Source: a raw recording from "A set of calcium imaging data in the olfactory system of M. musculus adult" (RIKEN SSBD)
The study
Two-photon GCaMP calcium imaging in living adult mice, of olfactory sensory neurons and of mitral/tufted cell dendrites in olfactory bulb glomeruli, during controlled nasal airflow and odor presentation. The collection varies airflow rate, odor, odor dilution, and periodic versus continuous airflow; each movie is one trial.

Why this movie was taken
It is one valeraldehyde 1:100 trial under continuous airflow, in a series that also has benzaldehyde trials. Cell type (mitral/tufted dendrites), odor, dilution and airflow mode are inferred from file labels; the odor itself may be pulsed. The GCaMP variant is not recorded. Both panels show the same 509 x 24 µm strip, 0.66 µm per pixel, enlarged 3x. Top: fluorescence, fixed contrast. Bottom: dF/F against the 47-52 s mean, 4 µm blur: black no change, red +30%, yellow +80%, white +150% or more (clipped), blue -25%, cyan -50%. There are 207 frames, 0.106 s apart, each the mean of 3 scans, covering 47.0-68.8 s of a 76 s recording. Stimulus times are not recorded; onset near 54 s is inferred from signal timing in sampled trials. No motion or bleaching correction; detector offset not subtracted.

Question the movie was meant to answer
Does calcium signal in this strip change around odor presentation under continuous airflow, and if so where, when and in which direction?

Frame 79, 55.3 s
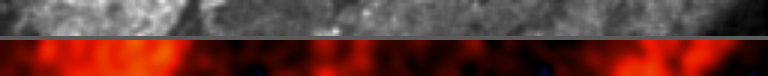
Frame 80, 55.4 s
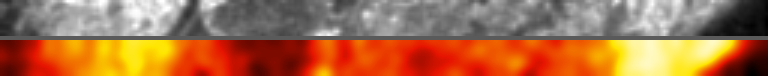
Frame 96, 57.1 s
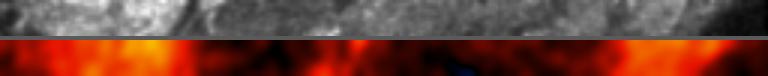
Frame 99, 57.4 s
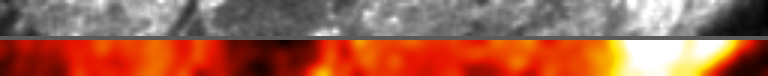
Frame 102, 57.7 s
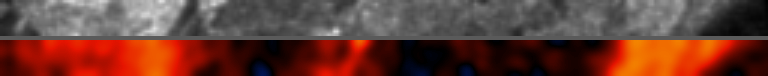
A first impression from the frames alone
A narrow border zone follows the distant dim end rather than the stretch beside it. At 55.3 s this zone rises by about a third in the same frame as the dim end, while the stretch between them gains only about 5%. At 58.3 and 60.9 s its small structure is again rising with the dim end before the stretch moves. In the troughs at 57.6, 57.7, 58.2, 58.7 and 59.4 s an oblique patch in the zone stays raised, as the dim end does, while the stretch is near or below baseline. Scattered light from the dim end would have to cross the stretch without lighting it, so the zone probably has its own input. It could be a thin slice of another responsive glomerulus, a tufted cell dendrite, or a juxtaglomerular cell. An interneuron or short-axon cell linking territories is an attractive guess, but GCaMP is inferred to be in mitral/tufted cells. The notes treat the pulsing structure as one dendrite or soma; its dim-end timing and the persistent neighbouring patch are not explained.

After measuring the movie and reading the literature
Thin border structure keeps its own odor rhythm
In one field of a mouse olfactory bulb, a thin strip between two regions brightens slightly earlier and stays brighter than the tissue beside it in all three trials examined, and a second odor shows that its match to a distant region is a coincidence of timing rather than a link.

What this zone is made of, and why it is early, could not be tested: there is one plane, one field, no cell marker and no single-scan data.

What is seen is a zone about 36 µm wide, at the border between the weak portion and the long stretch, that behaves differently from both. In the first response frame it gains 38-43% while each neighbour gains 7-8%. Between later cycles an oblique patch stays 28-62% above baseline while the adjacent stretch sits between +9% and -7%. The reader saw this correctly, but the left portion rises 52% in that first frame, so an early rise does not tie the zone to the dim end.

The zone is not a blend of its neighbours: stretch plus weak portion explain at least 97% of variance inside the stretch but mostly 55-85% in the zone. Motion locked to the cycle is at most 0.14 pixel, far too little. Averaging three scans affects all positions alike.

The pulsing structure leads the adjacent stretch in 20 of 20 cycles and the oblique patch in 19 of 20, across two valeraldehyde trials and one benzaldehyde trial; no same-size box within the stretch is as early (0 of 33 and 0 of 28 in each movie). The lead is 37-76 ms for valeraldehyde and 30-49 ms for benzaldehyde. Cycles within a trial are not independent, so the real sample is three trials. Against a broader claim, the zone does not consistently lead the left portion under valeraldehyde (8 and 6 of 12 cycles).

Benzaldehyde settles the headline. There the dim end starts late and cycles about half a period away from the zone in 8 of 8 cycles. So the zone does not follow the dim end; under valeraldehyde the two are merely close in phase, the zone 20-51 ms ahead. The zone's peaks fade while the dim end's do not, although clipping of up to 8% of dim-end pixels makes that comparison weaker.

The gray image shows an oblique line crossing the zone under benzaldehyde, fainter here. My inference is one or a few mitral/tufted dendrites at a glomerular border; a sliver of an out-of-plane glomerulus remains a serious rival. The two sub-regions may be separate processes, and the benzaldehyde plane differs somewhat.

This is ordinary in kind. Sister tufted cells of one glomerulus differ in onset by tens of milliseconds (PMC6597857), and sister mitral/tufted cells diverge by odor (PMC5890244). The source paper was not found; the record does not mention the zone. What is left as new is a lead over neighbouring neuropil that keeps its direction across two odors, in one field.

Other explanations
1. Weighted sum of neighbours (the reader's refutation): low fit in the zone against at least 0.97 in the stretch; without a constant, stretch + weak gives R² 0.11 or negative under valeraldehyde. About 5% as a full account; some out-of-focus stretch signal surely contributes.

2. Scatter from, or a link to, the dim end: contradicted by near-antiphase in 8/8 benzaldehyde cycles and by rising before it. Under 5%.

3. Sliver of another responsive glomerulus out of plane: fits separate kinetics and the good left + dim fit under valeraldehyde (R² 0.82-0.91), which drops to 0.33-0.65 under benzaldehyde. The line-like shape argues against it as the whole account. About 25%.

4. Juxtaglomerular interneuron or short-axon cell linking territories: mitral/tufted expression is only inferred; nothing measured shows linking. About 7%.

5. Motion or focus: cycle-locked in-plane shift at most 0.14 px, predicted effect far below the modulation; focus changes cannot be measured in one plane, but the raised signal ends with the odor. About 3%.

6. Averaging, clipping, display: each frame averages 3 scans equally at all positions, which blurs time but should not create a lead between positions; onset order below about 0.1 s rests on harmonic fits. The gray panel clips up to 7-8% of dim-end pixels in single valeraldehyde frames and about 1% on average, so the dim end's flat peaks are partly clipped; in benzaldehyde clipping is at most 0.1%. Unsubtracted offset changes amplitudes and fits of dF/F level, not lags.

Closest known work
NEAREST: PMC6597857 (passages opened): two-photon GCaMP with artificial inhalation. Sister superficial tufted cells of one glomerulus differ in onset and time to peak (onset SD reported as about 45 ms) and are plotted against their glomerular signal. Same: local mitral/tufted elements differ by tens of ms from neighbouring signal, close to our 30-76 ms. Differs: somata, single slow inhalations, identified cells; no continuous airflow and no border process. Left as new: only that a border zone's lead over its neighbour keeps its direction across two odors, in one field and three trials.

PMC5890244 (passages opened): sister mitral/tufted cells of the M72 glomerulus respond with diverse timing and polarity, depending on odor. Same principle; electrophysiology.

PMC3578271 (passages opened): odor-responsive juxtaglomerular cells cluster within about 20 µm of their parent glomerulus's border. Relevant to location; all juxtaglomerular cells, not cycle timing.

PMC8059884 (search opening only): diverse glutamate-input dynamics onto mitral/tufted dendrites.

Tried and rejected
Not runnable: the z-stack and single-scan onset comparison that the reader asked for. Came out against the reader: the dim-end match (near antiphase in benzaldehyde, 8/8 cycles), and specificity of the first-frame rise (left portion rises at least as much). Came out against my wider reading: no consistent lead over the left portion in valeraldehyde (puls 8/12, oblq 6/12 cycles), one reversed oblq cycle in benzaldehyde, one oblq cycle behind the dim end in movie 61, and a lead that is not constant in size. Rejected: neighbour mixture and in-plane motion. Two scripts stopped on errors (registration in a check, dimensions) and were rerun as checks. The count of 4/8 for puls leading the dim end in benzaldehyde is a wrap at half a cycle, not an even split.

